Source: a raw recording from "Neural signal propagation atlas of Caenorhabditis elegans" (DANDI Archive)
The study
The authors stimulate single head neurons one at a time in immobilized, awake C. elegans while imaging calcium across the head, to measure how activity passes from each neuron to others and compare this with the anatomical wiring.

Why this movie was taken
It is one excerpt of many recordings collected for that map, not chosen for what it shows. The animal is an L4 larva (worm 0), wild-type background, strain AML462, with nuclear GCaMP6s (brighter = more calcium) and the light-activated actuator GUR-3/PRDX-2 throughout its neurons. Left: fluorescence; small spots are neuronal nuclei, much larger blobs are probably not neurons. Right: dF/F against the first 7 s, orange up, blue down, saturating at ±60%, each frame averaged with the one before. A ring marks the laser's aim from 3 s before a pulse, red during it. Pulses: URXL, 7.5-8.0 s; an unidentified neuron, 38.3-38.8 s. Each of 119 frames is a maximum projection of about 25 planes, 2 volumes/s, 0-59.01 s, so depth is lost. No motion or bleaching correction: movement gives paired orange and blue edges, and a flash only during a pulse can be laser artefact. Scale not recorded; view may be rotated or mirrored.

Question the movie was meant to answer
Does calcium change in the targeted neuron or in other neurons around each pulse, and if so where, when and in which direction?

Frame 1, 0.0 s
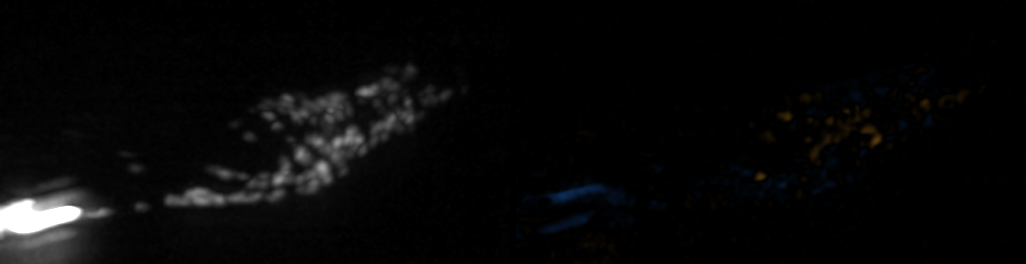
The head nervous system of this immobilized, awake L4 worm is at rest before stimulation, with only modest differences in calcium among its neurons. GCaMP6s in the nuclei shows neurons crowded into the ganglia around the nerve ring, the main neuropil. The cluster narrows at one end, probably toward the nose, while a thin file at the other is probably the retrovesicular ganglion leading into the ventral cord. The much larger, saturated body beyond it is probably not neuronal.

Worm neurons signal largely with graded potentials, through chemical synapses, gap junctions and diffusing neuropeptides. Depolarization opens calcium channels, and the nuclear reporter follows that calcium with some delay. GUR-3/PRDX-2 lets a light pulse excite a chosen cell. The first target, URXL, belongs to a pair known from other work as tonic oxygen sensors, so it may already be active in air.

No target is marked yet. Several mid-head nuclei sit slightly above their own 7-second average and others slightly below, which could be spontaneous activity, though early bleaching or small shifts could also contribute. The opposing faint changes argue against a single head-wide calcium event. The decrease along the large body's edges more likely reflects movement or its own fading than neural inhibition.

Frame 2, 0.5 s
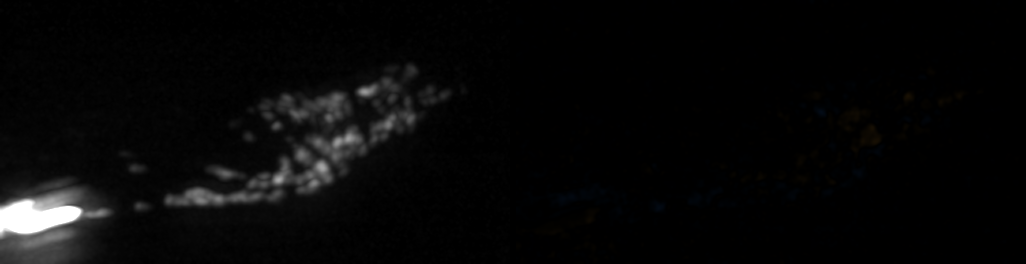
The head neurons remain at rest, and no calcium event begins in this half second; no target is marked yet. Most of the small departures from baseline seen at the start shrink together, in mid-head nuclei and along the large, probably non-neuronal body alike. The strip below that body even turns from slightly under baseline to slightly over.

Nuclear GCaMP6s usually takes a second or more to lose a signal, because calcium must leave the nucleus and the sensor must release it. So rapid, simultaneous fading in unrelated tissues probably reflects a slight shift or refocusing of the animal, rather than neurons repolarizing. This weakens the earlier suggestion of spontaneous activity, and the large body's recovery argues against its steady fading.

A few mid-head nuclei stay faintly above their average. They could hold slightly more calcium, but the difference is too small to separate from residual movement, especially as this frame is averaged with the last.

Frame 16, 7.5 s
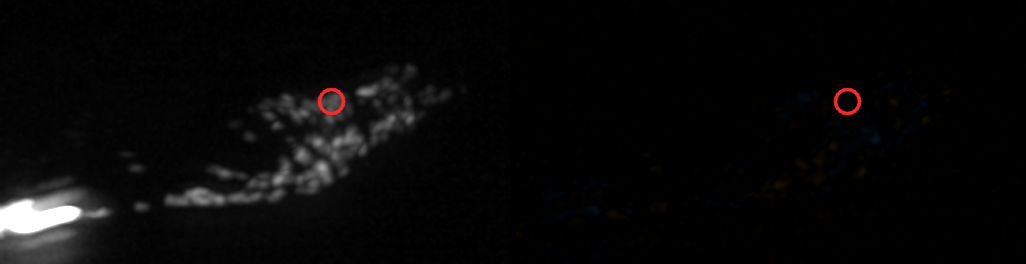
The light pulse on URXL has just begun, and neither URXL nor its neighbours show a calcium response yet. The target lies in the nuclear group opposite the side continuous with the presumed ventral cord, which fits URX's known dorsal position. Its nucleus stays near baseline before the pulse and in this first pulse frame, with no obvious laser flash.

A missing immediate response does not mean stimulation failed. GUR-3 and PRDX-2 must first turn light into depolarization, probably through a peroxide-related signal. Calcium must then enter and reach the nuclear sensor, and averaging with the pre-pulse frame would dilute any early rise.

Through the preceding seven seconds, faint rises and falls appeared in mid-head nuclei and the file behind them, then faded or reversed within a second or two. The large, probably non-neuronal body's edges also reversed repeatedly, so slight movement remains the likelier cause. This leaves a quiet baseline, against which only a sustained, nucleus-shaped change would be convincing.

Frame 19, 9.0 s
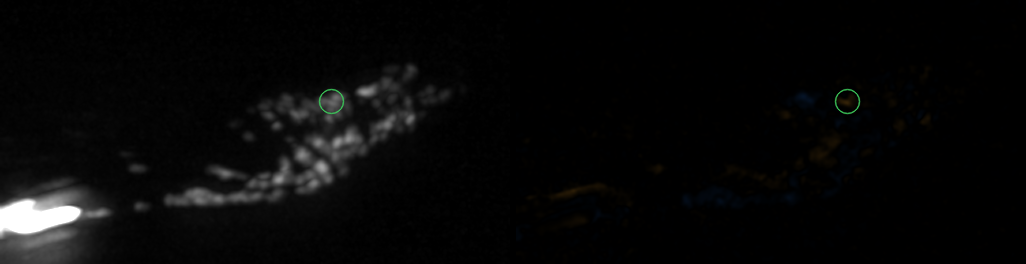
URXL glows under the laser, but no calcium rise is established yet. Its position brightens by about 30% during the pulse at 8.0 s, when light also rises faintly across the whole field. Its own fluorescence is back at baseline half a second later, so the glow at 8.5 s is only pulse light carried over by averaging. At 9.0 s, free of pulse frames, URXL is again about 20% up. That could be the first calcium entering after GUR-3/PRDX-2 depolarized the cell, but it lasts a single frame and is no stronger than swings elsewhere. Nuclear GCaMP6s does not normally switch off within half a second, which also marks the first glow as laser light.

No clear spread to other neurons follows. The mid-head increase was already faintly present at 7.5 s, so it may be spontaneous activity or movement. A nucleus behind URXL in the same group looks dim, but it had already slipped slightly below its starting level before the pulse. The presumed retrovesicular ganglion dims while the large body's edge brightens, suggesting a shift of the animal rather than inhibition by URXL.

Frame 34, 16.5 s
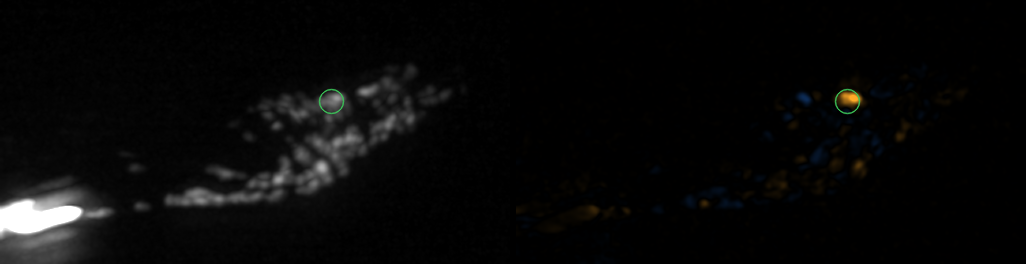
URXL, or a nucleus overlapping it in this projection, is now undergoing a sustained calcium rise that began after the laser was off. The target is nearly back to baseline at 10.0 s, climbs from 10.5 s, passes 50% by 12.5 s and reaches almost twice its resting fluorescence by 16.5 s. Laser light cannot explain this, and the missing matching loss beside it argues against movement. The earlier glow was laser light, with the real response arriving seconds later.

Such a slow build-up could reflect lingering GUR-3/PRDX-2 signalling and continued calcium entry. In other work, URX responds to oxygen with non-adapting calcium signals that involve L-type channels (PMC4440410), so the cell can hold itself active. A spontaneous rise remains possible.

A nucleus behind URXL in the same group does the opposite, dimming steadily to almost 40% below its starting level. Its decline began before the pulse, so URXL's stimulation did not start it; a tonically active neuron falling quiet, or a small change of focus, could explain it. One nucleus across the head stays modestly raised from 10.0 s, at about the time URXL starts to climb. Neither shows clear downstream signalling.

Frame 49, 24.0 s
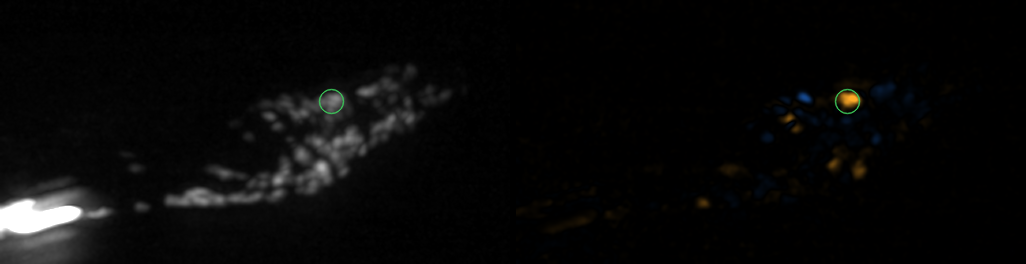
URXL, or the nucleus overlapping it, holds its calcium high for the whole interval, so the response has become a plateau lasting more than ten seconds after the pulse. It weakens slightly at 21.5-23.0 s and recovers by 24.0 s. The large non-neuronal body dims and recovers with it, so a small shift could explain the dip better than repolarization. A sustained plateau implies that calcium entry still balances removal. Persistent GUR-3/PRDX-2 signalling or URX's own tonic excitability could maintain it.

Two adjacent nuclei behind URXL, away from the presumed nose, become new candidates for a delayed response. They start faintly at 18.0 s, and both are raised from 20.0 to 23.0 s. By 24.0 s paired gains and losses cut across them, so movement contributes. The raised nucleus across the head strengthens to about 40% above baseline. The dimming nucleus near URXL has now lost about half its starting brightness, and a cell noseward has lost about a fifth. Bleaching would affect the whole head alike, so the first looks more like falling calcium or a change of focus in that cell. Because that fall predates the pulse, it is poor evidence for inhibition by URXL.

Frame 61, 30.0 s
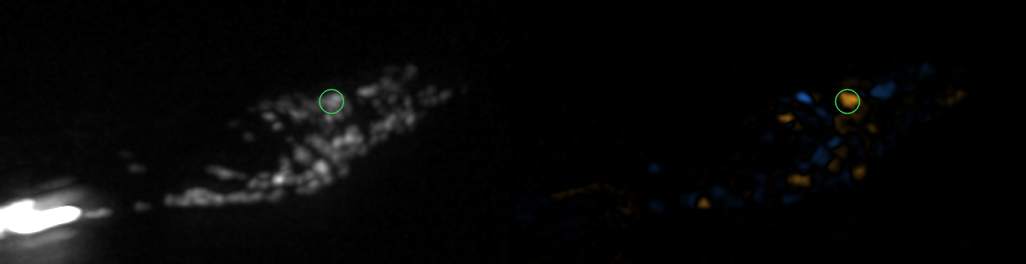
URXL, or the nucleus overlapping it, keeps its calcium high until more than twenty seconds after the pulse, though at a slightly lower level than at 24.0 s. It eases by 25.0 s and then holds, so this is a step down within the plateau rather than steady recovery. Calcium entry probably still nearly balances removal, through lingering GUR-3/PRDX-2 signalling or URX's own tonic excitability.

The two candidate followers behind URXL now part ways. Both nearly fade by 26.0 s; only one returns, strengthening to 29.0 s and weakening by 30.0 s, while a thin loss along its edge implicates movement. This weakens the case for a shared delayed response to URXL.

On the presumed ventral side of the head a nucleus begins to brighten from about 28 s and reaches roughly 40% above baseline by 30.0 s. It starts some twenty seconds after the only pulse so far, so spontaneous activity is at least as likely as delayed recruitment by URXL. The nucleus dimming beside URXL loses still more signal, to about 60% below its start, while the raised one across the head stays steady. Neither change has a new onset that would suggest fresh signalling.

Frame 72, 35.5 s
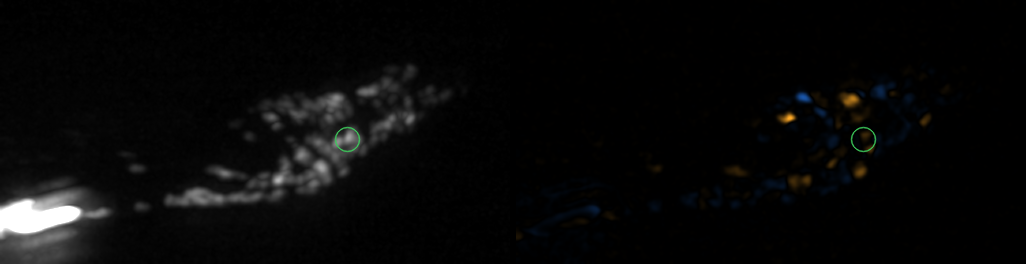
URXL, or the nucleus overlapping it, still holds its calcium high about 28 seconds after its pulse, with only a slight easing at 35.5 s. Calcium entry probably still nearly matches removal, though the movie cannot tell lingering GUR-3/PRDX-2 signalling from URX's own tonic excitability.

The remaining candidate follower behind URXL strengthens at 32.0-33.0 s, drops by 33.5 s and is strong again at 35.5 s. That half-second drop is too quick for nuclear GCaMP6s to lose calcium. A patch of low mid-head signal also fades when this nucleus is strong and returns when it weakens, so small shifts in focus probably drive much of the change. This further weakens the case for transmission from URXL. The ventral nucleus that began brightening near 28 s is steadier, holding about 40% above baseline with no further pulse, so it is probably a spontaneous or very delayed rise.

The unidentified second target, among the mid-head nuclei, is now marked but not yet stimulated. It sits near baseline, with faint gain toward one edge, so only a larger, sustained rise would be convincing. Since URXL and the ventral nucleus are active, the next pulse will probably reach a network not fully at rest.

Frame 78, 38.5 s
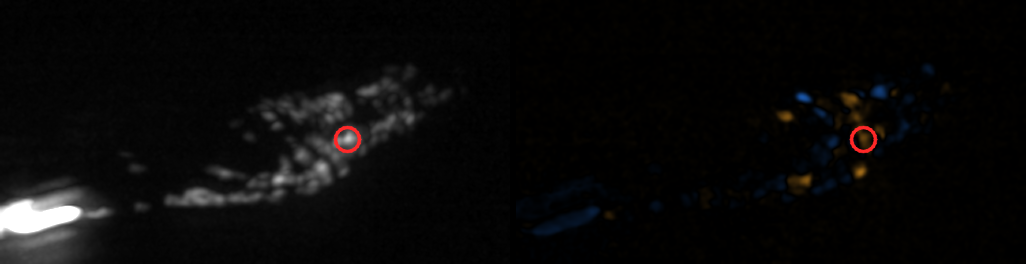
The second target has just come under the laser, and its nucleus brightens in this first pulse frame, but this cannot yet be called a calcium response. The cell's earlier faint gain had nearly gone from 36.5 to 38.0 s, so the rise is new. A dim spot just noseward brightens at the same instant and light rises faintly across the whole field, so scattered laser light is the likeliest cause of both. With URXL, the sustained rise came seconds later, after GUR-3/PRDX-2 had time to drive calcium entry, so the test is whether this one outlasts the pulse.

Before the pulse, URXL, or the nucleus overlapping it, stepped down at 36.5-37.0 s but stayed raised. The candidate follower dropped with it and mid-head nuclei dimmed, which suggests a brief focus shift. By 38.0 s, however, total head fluorescence has recovered while URXL has not, so it has probably lost about a third of its earlier calcium signal. URXL is therefore still partly active as the second pulse arrives, and the ventral nucleus remains raised too.

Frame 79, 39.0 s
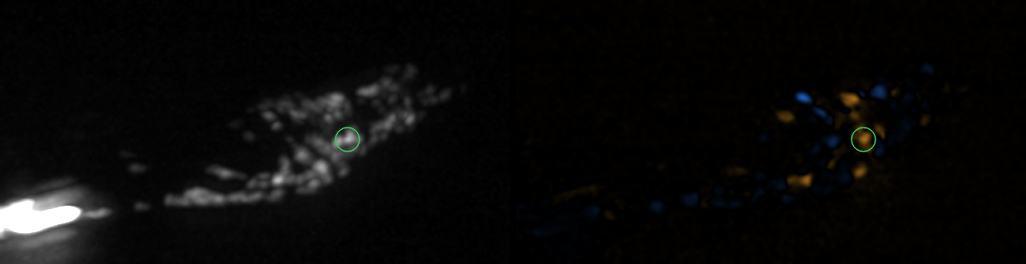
The second target keeps some of its brightening as the laser goes off, so a calcium rise may be starting, but it is not yet established. The dF/F signal strengthens at 39.0 s because averaging still includes the pulse frame. A faint remnant of the whole-field glow also persists, so laser light may still contribute. The nucleus itself has dropped from about 50% to 20-40% above its resting level. The dim spot noseward has already lost nearly all its own signal, as expected of scattered light and not of a neuron with nuclear GCaMP6s; its trace in dF/F is carried over.

The nucleus on the target's other side from the spot, away from the nose, does not brighten beyond its usual variation, so no neighbour is yet convincingly recruited. URXL, or the nucleus overlapping it, stays raised, as do the nucleus across the head and the ventral nucleus, all of which were up before this pulse. GUR-3/PRDX-2 acted over seconds in URXL, so the test remains whether the target's signal persists.

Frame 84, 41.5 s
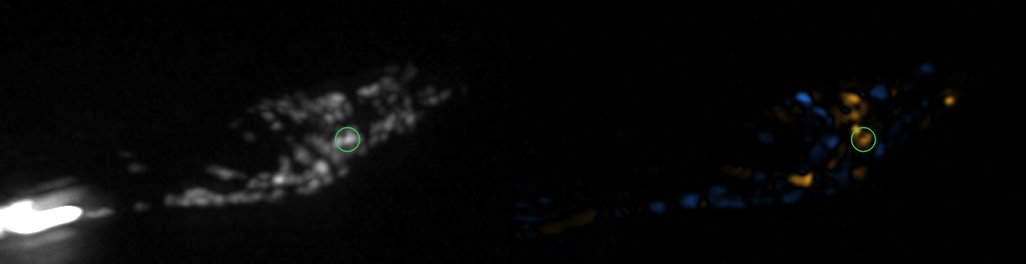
The second target keeps a calcium signal three seconds after its pulse, so a real response is now likely. Its gain falls by 39.5 s, when pulse light no longer contributes, but stays about 20% above its pre-pulse level and then climbs to about 40% by 41.5 s. A small early step followed by a slow climb is what GUR-3/PRDX-2 driving calcium entry would produce.

Two other sites become candidate followers. A small spot on the target's edge, toward URXL, climbs in every frame from 40.0 s and has about doubled by 41.5 s. An isolated nucleus near the presumed nose rises from 40.0 s and has more than doubled by 41.5 s. Both rises are steady, lack a clear matching loss and far exceed the frame-to-frame flicker, so they resemble calcium entry. The spot lies so close to the aim that the laser may have excited it directly; the nose-end nucleus is too distant for that, leaving transmission or spontaneous activity.

The old follower behind URXL nearly vanishes within a second, so focus still flickers, but such flicker does not build steadily. URXL, or its overlapping nucleus, remains raised, so its activity could also contribute.

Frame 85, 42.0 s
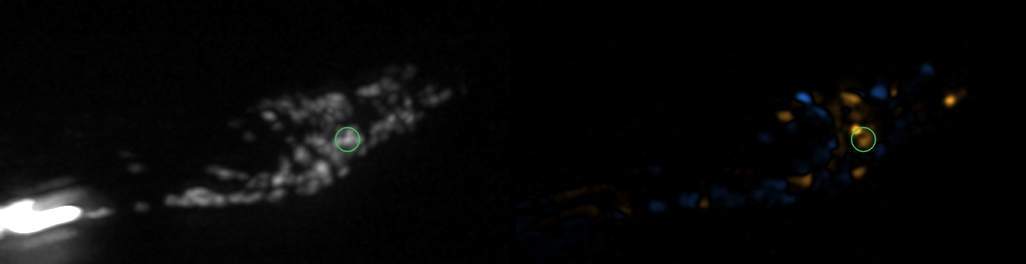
The small spot on the target's edge, toward URXL, surges to nearly two and a half times its resting fluorescence, the strongest proportional change beside the target so far. The nose-end nucleus reaches a similar gain, so both candidate followers rise together three to four seconds after the pulse. The second target itself stays about 40% up and still has its main rise, if any, ahead of it. A neighbour receiving fast synaptic or electrical input could outrun its driver in this way, but so could a small cell caught directly by the laser, since the spot touches the target. A nucleus sliding into place is less likely: the head hardly moves sideways and no matching loss appears beside the spot.

Focus flickers in this half second. The old follower behind URXL reappears abruptly with a faint loss beside it, the ventral nucleus drops and URXL, or its overlapping nucleus, weakens, while the nucleus across the head strengthens. Changes this quick and opposite in sign are poor evidence of calcium leaving or entering those cells. The nose-end nucleus holds its gain through the shift, which favours a real calcium rise there, evoked or spontaneous.

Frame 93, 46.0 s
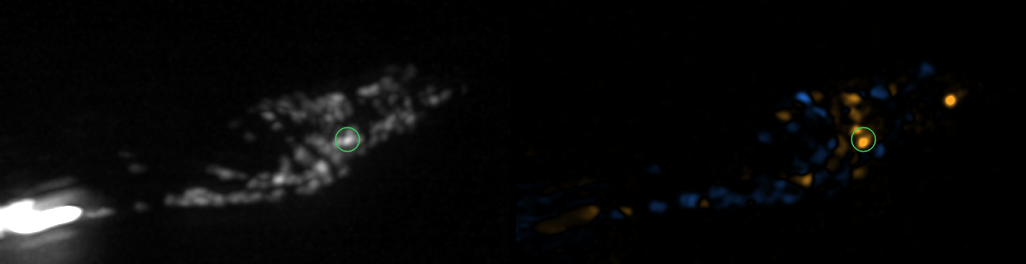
The second target, or a nucleus overlapping it, now shows a strong, sustained calcium rise that the laser cannot explain. A compact, nucleus-shaped signal climbs from about 42.5 s to roughly twice its resting fluorescence at 46.0 s, nearly eight seconds after the pulse. The dF/F display is saturated there, so the raw fluorescence shows the size better. It keeps climbing while the large non-neuronal body darkens and recovers, so movement is an unlikely cause. URXL's steep rise also came about five seconds after its pulse, so slow GUR-3/PRDX-2 signalling probably drives both.

The isolated nucleus near the presumed nose keeps climbing to about three times its resting level, apart from brief dips that match its usual flicker. It is the best distant follower candidate, but it began rising at 40.0 s, before the target's main increase, so shared input or spontaneous activity remains possible.

The spot on the target's edge has passed its peak of 42.0 s and declines to less than twofold as the target grows. That rise and gradual fall look like a transient calcium response, the earliest beside the target, evoked by fast input or by the laser directly. URXL, or its overlapping nucleus, dips and recovers roughly with the large body, so it probably remains active.

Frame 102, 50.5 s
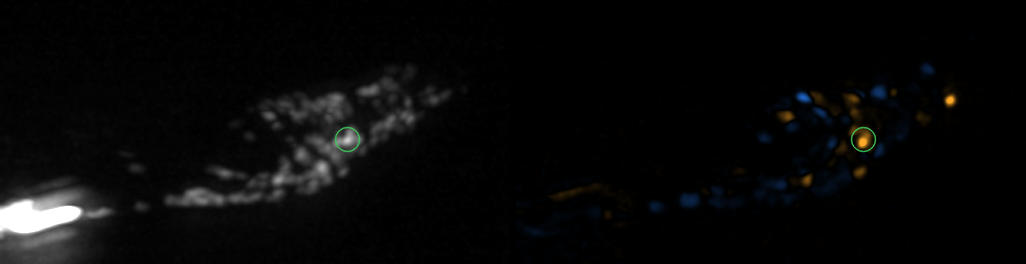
The second target, or a nucleus overlapping it, has moved from rising to holding, keeping about twice its resting fluorescence twelve seconds after the pulse. It peaks near 47.5 s and has lost only a little since, though display saturation hides that small decline. Its signal stays compact while the large non-neuronal body fades and reverses along its edges, so focus shifts do not explain it. As with URXL, the plateau implies that calcium entry now roughly balances removal, probably through lingering GUR-3/PRDX-2 signalling or the cell's own excitability.

The isolated nucleus near the presumed nose also stays high, at nearly three times its resting level. Their parallel plateaus fit coupling or shared input, but its early rise still leaves the direction open. The spot on the target's edge keeps shrinking but is still about 50% up, so its calcium is decaying over many seconds, as a genuine transient would, while its neighbour stays active. The nucleus across the head and the ventral nucleus stay raised, as they were before this pulse.

URXL, or its overlapping nucleus, remains moderately raised. The old follower behind it brightens at 47.5 s beside paired losses, fades by 50.0 s and returns at 50.5 s, again favouring movement over transmission.

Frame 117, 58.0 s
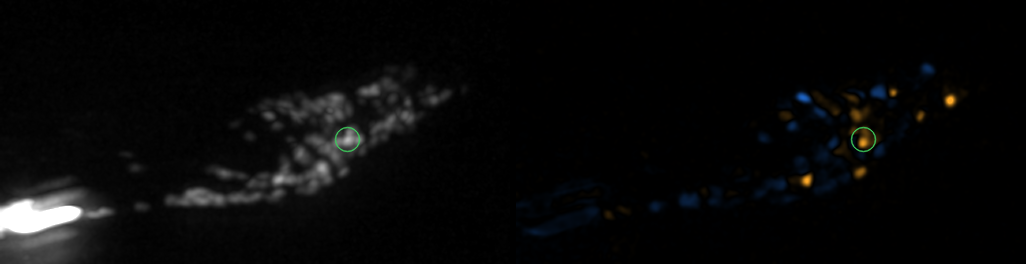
The second target, or a nucleus overlapping it, is slowly coming off its calcium plateau almost twenty seconds after the pulse. Display saturation makes it look flat through 55.5 s, but its fluorescence slips from about twofold near 52 s to about 75% above rest at 58.0 s. Calcium removal is probably starting to outpace entry as GUR-3/PRDX-2 signalling wanes. URXL, or its overlapping nucleus, also declines, to about 30% above its start.

The ventral nucleus behind the target climbs instead, from about 65% above rest at 50.5 s to roughly twofold by 58.0 s, without an obvious matching loss. Because it was already raised before the second pulse, this is a further step in an ongoing rise, probably spontaneous, although delayed recruitment could add to it. Two small nuclei noseward of the targets, the more dorsal already raised before this pulse, gain strength in these last seconds as well. With no pulse close in time, such drifts show how much calcium changes unprompted or for reasons this movie cannot resolve.

The isolated nucleus near the presumed nose stays high as the target eases, slightly weakening the case for tight coupling. The spot on the target's edge has decayed to about a third above rest. The old follower behind URXL keeps flickering, consistent with movement.

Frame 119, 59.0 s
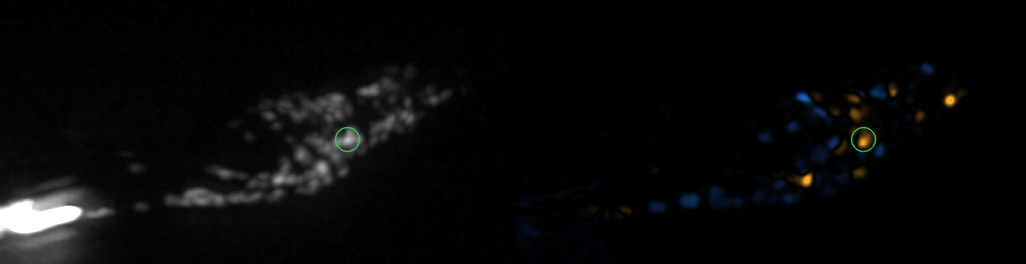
The second target, or a nucleus overlapping it, still holds calcium about 75% above rest as the movie ends, some twenty seconds after its pulse. It changes little in this last second, so its recovery, if begun, is slow. The isolated nucleus near the presumed nose and the ventral nucleus behind the target also stay high, though a faint streak growing beside the ventral one suggests some movement. The nucleus across the head dims in dF/F, and the old follower behind URXL fades within half a second, again too quickly for nuclear GCaMP6s.

Overall, both targeted sites show slow, sustained calcium increases that outlast the laser, consistent with GUR-3/PRDX-2 activation. Transmission remains unproven. After the second pulse, the spot touching the target rose first but may have been lit directly; the nose-end nucleus rose next and is the best distant candidate. The ventral nucleus was rising before that pulse and is a poor one. One trial cannot exclude spontaneous activity. The deepest decrease, in the nucleus behind URXL, began before the first pulse, and the others are not clearly pulse-linked, so they do not establish inhibition.

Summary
The neurons of this immobilized L4 head signal mostly through graded potentials, synapses, gap junctions and neuropeptides. GUR-3/PRDX-2 lets light excite a chosen cell, and nuclear GCaMP6s reports the calcium that follows, with a lag. Activity is low before the first pulse. URXL, or an overlapping nucleus, glows at 8.0 s from the laser and returns to baseline. Its calcium then climbs from 10.5 s, nearly doubles by 16.5 s, steps down at 36.5-37.0 s and is still about 30% up at the end. The second target flashes at 38.5 s, keeps about 20% afterwards, climbs from about 41 s to twofold near 47.5 s and declines slowly to about 75%. A spot touching it peaks first, at 42.0 s, then decays. A nucleus near the presumed nose rises from 40.0 s to about threefold and stays high. A ventral nucleus brightens from 28 s, between the pulses, and one nucleus behind URXL loses about 70% of its signal. The head hardly moves sideways; small focus changes cause much of the flicker.

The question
The movie answers partly. Calcium probably increases at both targeted sites: URXL from about 10.5 s (strong at 16.5 s), and the second target slightly by 39.5 s, then strongly (half its rise by 42.5 s, still raised at 59.0 s). Both rises outlast the laser, though overlapping nuclei cannot be excluded. After the second pulse two other sites increase: the touching spot, half-risen at 41.0 s and fading after 42.0 s, and the nose-end nucleus, half-risen at 41.5 s and sustained. The spot may have been excited directly; the nose-end nucleus is the best distant follower. The ventral nucleus is not good evidence, because it was about 40% up before that pulse. No convincing follower of URXL appears, and the decreases do not align with either pulse. One trial per target cannot separate transmission from spontaneous activity, and in another recording from this dataset nuclei rise by more than half long after its only pulse.

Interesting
1. Both targets flash, fall back, then reach half their main rise four to five seconds after the pulse and stay high for more than ten seconds. Another animal's RIAL and ADLL targets also rise seconds after the pulse. Slow GUR-3/PRDX-2 signalling or each cell's own excitability could explain this. I am fairly sure of the time course, not the cause. Repeat pulses with cytoplasmic GCaMP, in animals with and without the actuator, and in URX lacking L-type channels.

2. The touching spot and the nose-end nucleus both rise before the second target's main climb, one briefly and one lastingly. They could amplify its small early signal, share input with it, be directly lit (the spot) or be spontaneously active (the nose-end cell). Confidence in the rises is high, in a link low. Identify the cells with NeuroPAL, then compare repeated pulses, pulses aimed just off the target, sham pulses and *unc-13* or *unc-31* mutants.

3. The nucleus behind URXL dims steadily from before the first pulse to about 70% below its start by 50 s, while the typical nucleus loses only about 5%. Bleaching cannot explain that; falling tonic calcium or slow movement out of focus could. Confidence in a neural cause is moderate to low. Record without pulses, with a calcium-insensitive reference and motion correction in depth.

